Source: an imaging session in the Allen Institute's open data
# Deep visual cortex keeps working through a mouse's 28-minute break

Twenty-two minutes into an hour of reporting picture changes for water, this mouse quit. For 28 minutes it mostly ran on, pupils wide, and let 151 of 153 changes pass. Then it went back to work. Because it returned, the effect of working can be partly separated from the effect of passing time.

The excitatory neurons deep in its primary visual cortex barely registered the break. They answered the same pictures at nearly the same average strength. The mouse's legs showed that it still saw the changes, because it kept slowing down for the very pictures it would otherwise have licked for. What did alter the cells was drinking, which halved their responses, and long rests, which cut them further still.

## The circuit and the experiment

Primary visual cortex receives signals from the eye by way of the thalamus. Its deeper excitatory neurons send the result to other cortical areas and to structures that guide movement, such as the striatum and superior colliculus. The 138 cells studied here (a few may be dendrites or duplicates) lay in one plane about 0.4 mm across and 375 micrometres down. That is probably near the border of layer 4, the main input layer, and layer 5, a main output layer. They made the calcium indicator GCaMP6f, which brightens when a cell fires. Activity is given as a percentage rise over resting fluorescence.

The mouse, a four-month-old female, was head-fixed on a running disc. One of eight photographs flashed for a quarter of a second every three quarters of a second, and licking when the picture changed earned water. The pictures were familiar from nine earlier sessions. One thing was new: for the first time in this animal's training, some flashes (196 in all) were left out. Five minutes of grey screen came before and after the task, and ten showings of a 30-second film ended the session.

Around the cell bodies lies the neuropil, a mesh of axons and dendrites from many neurons. Its glow was strong enough here to make almost every cell look responsive, and has been subtracted from the cells' signals. A little screen light also reached the detector, at exactly the logged picture times, which confirms the timing.

Seventy cells were picture-driven, meaning that at least one picture reliably raised their fluorescence by 2% or more. The count runs from 60 to 80 depending on how much neuropil is removed. These cells were choosy: 43 answered just one picture, and on separate trials a typical cell's second-best picture gave 31% of its best response. The stronger cells reached half their peak about 0.12 seconds after picture onset. Such sparse coding is well known in this area (Yoshida and Ohki, 2020).

## The picture code outlasts the will to lick

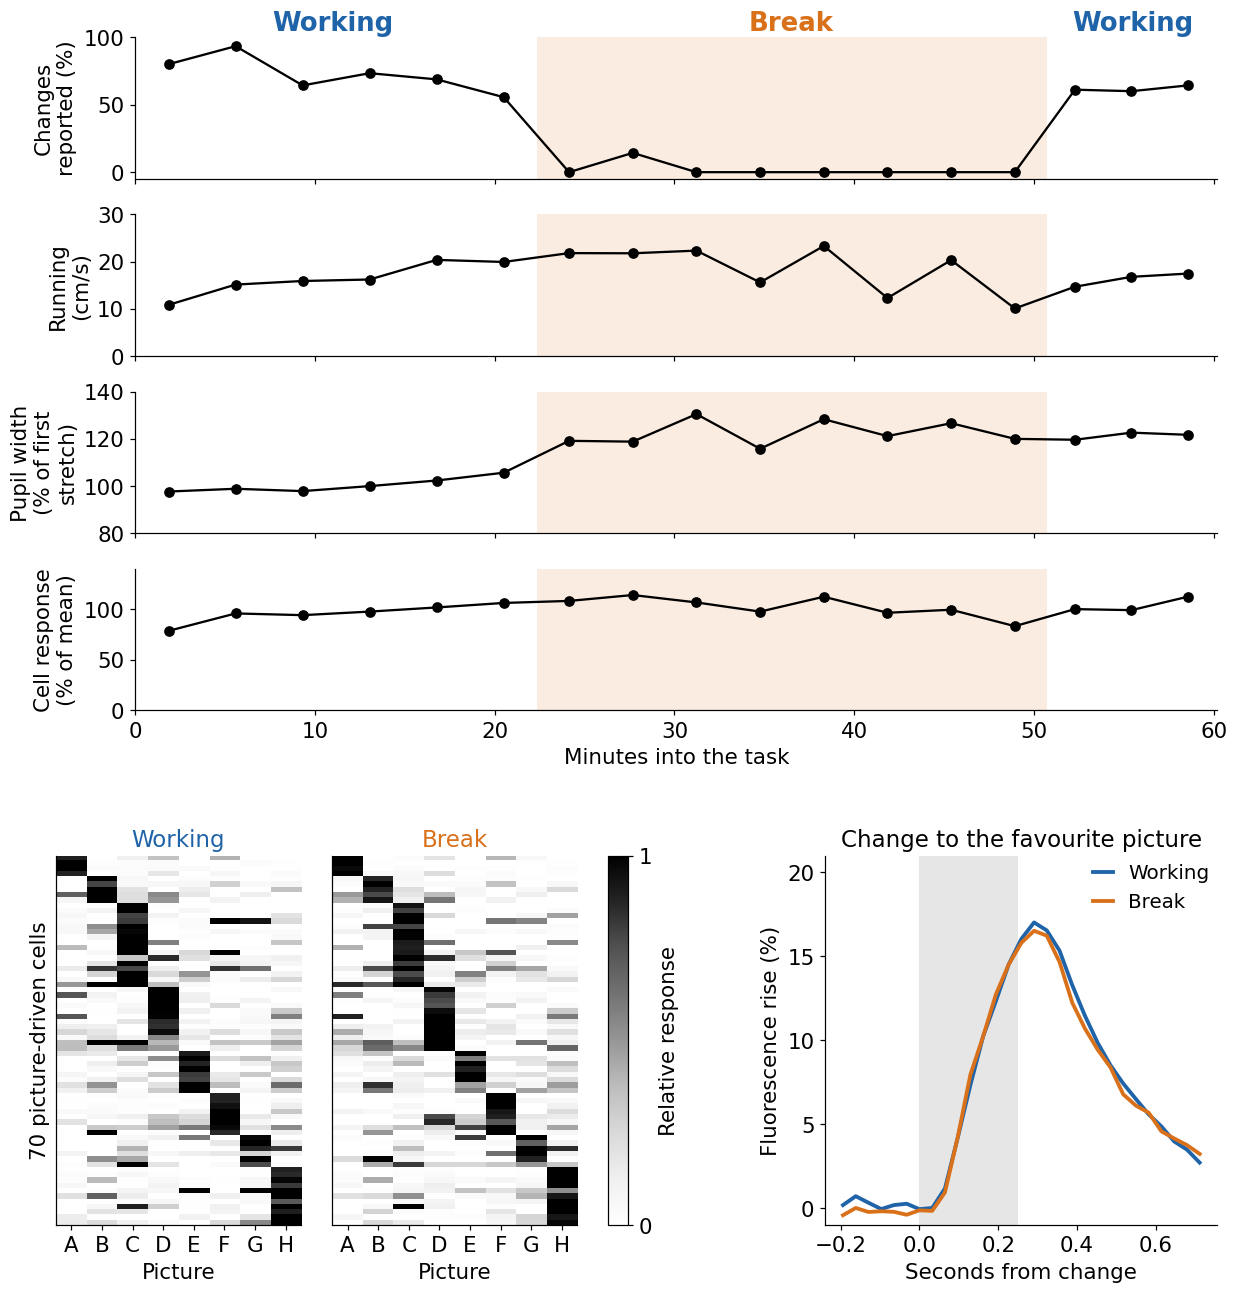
*Top: behaviour and cell responses through the task. Bottom: each cell's picture preferences, and the average response to a change, while working and during the break. Pictures are lettered from most to least often reported.*

The mouse reported 72% of changes before the break, 1% during it and 62% afterwards. While working it licked on only 1 of 19 sham changes, when the picture stayed the same. Apart from four rests of about 40 seconds, it stayed active in the break. It averaged 18 cm/s, against 16 while working, and its pupil was 24% wider than in the first stretch. Other work finds that mice disengage at both very small and very large pupil sizes (Hulsey and colleagues, 2024). High arousal cannot be the whole explanation here, since the pupil was still 21% wider when work resumed.

When the picture changed to a cell's favourite, the response averaged 12.5% while the mouse worked and 12.6% during the break. The data allow a difference of about a tenth in either direction. Responses to repeated pictures matched as well, and the strong cells stayed the strong ones (correlation across cells, 0.93). A readout of the population, built from the working periods alone, named the new picture on 98% of unseen working changes and 96% of changes in the break. Chance is one in eight. The readout used only the moments just after each flash, so stray screen light cannot explain it.

The stability was not perfect. Eighteen of the 70 cells differed between the two states, 11 stronger in the break and 7 weaker. However, placing the break at arbitrary times produced up to 14 such cells, and none remained once gaze, pupil, speed and elapsed time were allowed for. The neuropil's response to changes was 15% larger during work. Two other measures of the cells, one including their non-favourite pictures and one stressing large bursts, gave 11% and 17%. For the neuropil and the bursts, most of that advantage belonged to the first stretch and did not clearly return with the licking.

A small effect of engagement is therefore possible. The near-total loss of licking most likely arose downstream, perhaps in circuits that weigh a visual event against the wish for water.

## Two pictures are well encoded but rarely acted on

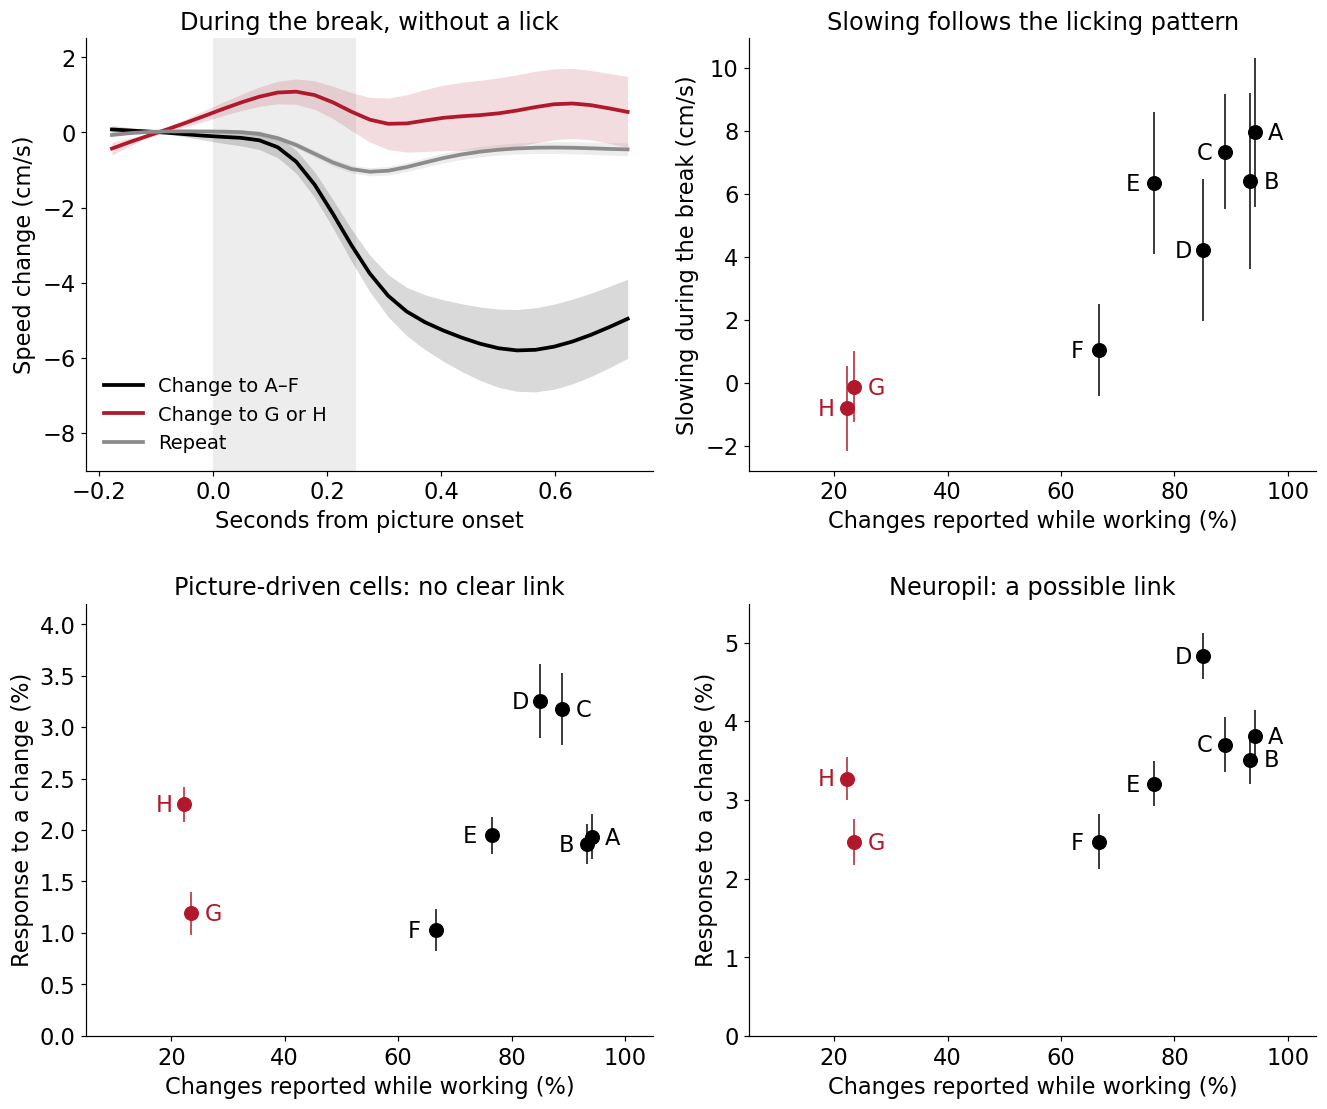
*Top left: running speed around pictures during the break. Other panels: each picture's slowing effect and the cortical response just after the flash, against how often the working mouse reported it. Bands and bars show standard errors.*

Even while working, the mouse neglected two pictures. It reported 84 of 100 changes to six of the pictures, but only 8 of 35 changes to the other two, G and H. Direction mattered. Changes from G or H to one of the six were caught 27 times out of 29, and the reverse changes 6 times out of 30. The mouse could evidently tell these pictures apart, yet their arrival seldom triggered a lick. Asymmetries of this kind are known in the task (Hu and colleagues, 2021).

The same pattern surfaced during the break, on changes that drew no lick. Running at about 24 cm/s, the mouse slowed by 5.4 cm/s within roughly half a second of a change to one of the six pictures. It slowed by 1 cm/s at most for an ordinary repeat and not at all for a change to G or H. Across the eight pictures, slowing in the break tracked reporting during work with a correlation of 0.9. Fewer than 1 in 1,000 reorderings of the pictures match that well.

The imaged cells did not share this neglect. Their activity identified G or H on 73 of 74 changes. H drew the third-largest population response, though G drew one of the smallest. The cells' response size bore no clear relation to how often a picture was reported (rank correlation about 0.1), nor did it predict the slowing from one trial to the next. The neuropil came closer. Its response tended to follow the ranking of pictures (0.7, inconclusive with only eight) and was somewhat larger on trials with more slowing (correlation 0.27). It could be either feeding the movement or reflecting it.

So the break did not disconnect vision from action, although the slowing need not pass through this cortex. One guess is that a learned link from picture to movement kept launching the first step of the response, the slowing, while the lick needed a motivation that had lapsed. Another is that some pictures are simply more arresting and drive both acts. This patch, which sees only a small part of each photograph, cannot decide between them.

## A change stands out more in the neuropil than in the cells

A leading account of this task holds that repetition weakens the synapses carrying a picture, so that a new picture stands out by arriving through fresh ones (Hu and colleagues, 2021). These cell bodies showed a modest version of the effect. Allowing for calcium left over from the previous flash, a favourite picture drew 17% more response as a change than as a repeat (95% interval, 11 to 23%). Fifty of the 70 cells leaned this way, and ten more than doubled their response. The excess was much the same during work (16%) and the break (19%), so it needs no intention to report.

The size depends on the measure. It runs from 4 to 56% according to how much leftover calcium is discounted. It was 30% when all pictures were counted, and a measure stressing large bursts, which also contains more neuropil signal, gave 2.5-fold. The neuropil itself responded 77% more to a change. A plausible reading is that adaptation mostly trims weak, widespread activity, while a cell that is well matched to a picture keeps answering it.

Omissions gave a further test. The working mouse licked during only 1 of 48 omissions, but at 41% of the pictures that followed one, against 9% of ordinary repeats. It treated the returning picture as somewhat new. That picture drew 42% more response than a repeat in the neuropil, and a marginal 7% more in the cell bodies. This fits synapses that partly recover during the longer gap, as the same account predicts.

## Drinking and long rests turn the cells down

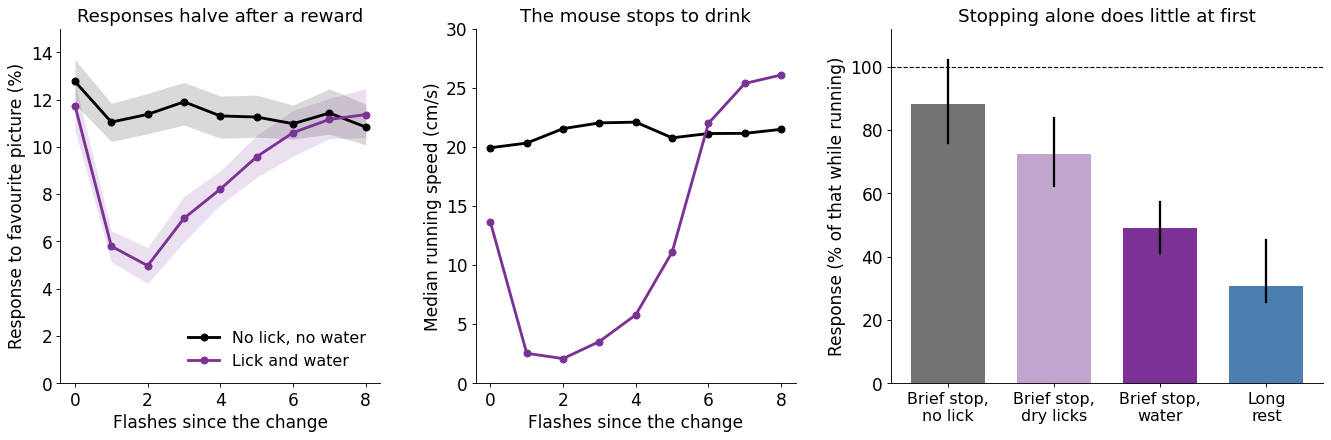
*Left and middle: responses and running after rewarded and missed changes. Right: responses in the first two seconds of three kinds of stop, and more than five seconds into a rest. Bands and error bars show 95% intervals.*

A large swing in the cell bodies followed each reward. The changed picture itself drew similar responses, 12 to 13%, whether the mouse reported it or not, although the neuropil answered reported changes about a quarter more strongly. On the next flash, the cells' response fell to 6% if the mouse was drinking but stayed near 11% if it had missed the change and run on. Sixty-three of the 70 cells were weaker after a reward. They recovered over about five seconds, as the mouse picked up speed. What looks like steep adaptation after a successful trial thus depends on what the animal does next.

Running is known to raise visual responses, probably through neuromodulators and local inhibitory cells, though the exact circuit is disputed (Pakan and colleagues, 2016). Yet stopping alone explains little of this sudden drop. In the first two seconds of a stop without licking, responses were only 12% below their running level. At the same low speeds they were 28% below if the mouse licked a dry spout, and 51% below if it got water. Something tied to licking or reward seems to suppress the cells. The brain also shifted by about 3 micrometres at those moments, which may exaggerate the loss. But the neuropil, which should be less sensitive to small shifts, lost about 40% of its response too.

Stillness acted more slowly. Away from rewards, responses were 40 to 50% smaller when the mouse stood still than when it ran, but most of that came from the few long rests. More than five seconds into a rest, responses were down by about two thirds and the pupil had narrowed by a quarter. The cells may therefore follow arousal more than the legs themselves. That would also explain why the break left so little mark: the mouse quit the task but mostly stayed alert.

## A few cells live in the gaps

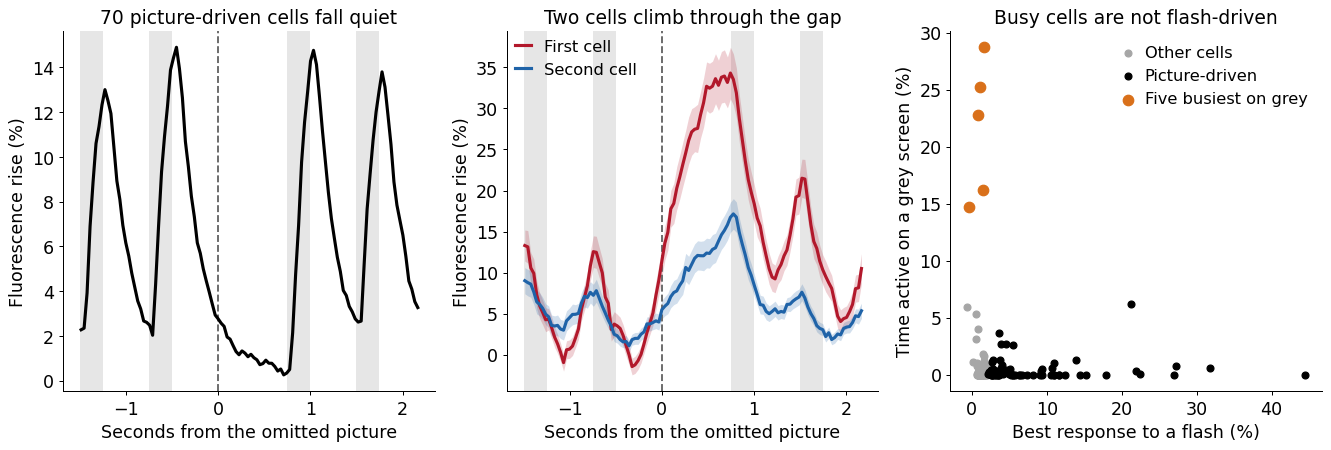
*Left and middle: activity around an omitted picture, due at the dashed line. Grey bars are real pictures. Right: each cell's activity on a blank screen against its best flash response.*

The first omissions this mouse had met caused no burst of surprise among the picture-driven cells, whose signal simply faded. Two other cells did the opposite. Each picture silenced them within about a tenth of a second. They resumed roughly a quarter of a second before the next picture was due, and if none came their signal kept climbing, to 33% and 14%. Eight more cells rose reliably during omissions, but by less than two percentage points.

The weaker of the two barely climbed until a quarter of an hour into the task. The stronger climbed on 82% of omissions, and as much on the first twenty as over the whole session. Its climb was the same during work and the break, and was about twice as large when the mouse ran. Neither the surrounding neuropil nor brain movement followed that time course. The cell also carried a trace of what had just been shown. By the end of an ordinary gap its signal stood at 44% after one picture and 4% after another. After the last picture of the task it gave a burst larger than in any omission, then subsided within seconds.

Since the climb begins in ordinary gaps, before anything has gone missing, it need not signal a violated prediction. A rebound from picture-specific inhibition is the simpler guess. Electrical recordings in this task likewise show cortical firing ramping straight through omissions (Nitzan and Buzsáki, 2025). In the upper layers such ramps are typical of VIP cells, a class of inhibitory neuron, and rare in excitatory cells (Garrett and colleagues, 2020). They are rare at this depth too. Both sources here had elongated bright cores, so they may be dendrites rising from deeper neurons.

These two belong to a group of five that dominated the visible activity when nothing was shown. On the grey screen, the median cell was detectably active less than 0.1% of the time. The five were active 15 to 29% of the time and supplied 62% of all the active time in the population. All were among the 15 brightest cells, and small events in dim cells go unseen, so that share is probably overstated.

None of the five counted as picture-driven, yet all five depended on which picture was being repeated. The other three gave sporadic large bursts, typically lasting two to four seconds, that spanned flash and gap alike and came more often with certain pictures. One averaged 35 to 38% during runs of two pictures and 5% or less during two others, with the mouse running in every case. That same cell reversed the usual effect of movement: on the grey screen its signal was about three times higher at rest than during running. The plane thus seems to hold two kinds of signal, brief reports of each flash from many quiet cells and slower, picture-dependent bursts from a few busy ones. The busy cells may be layer 5 output neurons, which are known for high ongoing firing, but nothing here identifies their targets.

## Silent cells and unlike neighbours

Many cells that ignored the eight pictures were waiting for something else. The film drove 61 cells repeatably, including 25 of the 68 that were not picture-driven. A cell's picture response said nothing about its reliability in the film (rank correlation 0.02). The most reliable film cell in the plane averaged under 1% for its best picture, yet reached 39 to 153% in every showing of the film.

That leaves 43 cells, 31% of the total, with no clear drive from either flashes or film, though weak responses could hide in leftover neuropil glow. They were not dead. Forty produced large calcium transients, and the median count over the session was 24, against about 74 in picture-driven cells. Narrow tuning is a likely reason for their silence, since eight pictures and one clip sample little of the visual world. The mouse also sat still for nearly all of the film, which probably lowered responses.

Neighbouring cells were hardly more alike than distant ones. The correlation between two cells' picture preferences averaged 0.05 at separations of 20 to 50 micrometres, 0.03 at 100 to 200, and about zero beyond that. The slight decline may arise because distant cells view different parts of each picture. Pairs closer than 20 micrometres were more similar (0.18), but their outlines often touched and may have shared light. This matches the intermingled layout known from mouse visual cortex, where adjacent neurons can draw on quite different inputs.

## What one session can say

These measurements come from one plane in one mouse with one break, and calcium signals miss many single spikes. The proposed mechanisms were not tested by any intervention. Within those limits, the deep excitatory cells reported which picture was on the screen, at a strength that fell with drinking and long rests but hardly with quitting the task. Their responses said little about whether a well-encoded change would lead to a lick, a brief slowing or nothing at all, though the surrounding neuropil carried a hint of it.

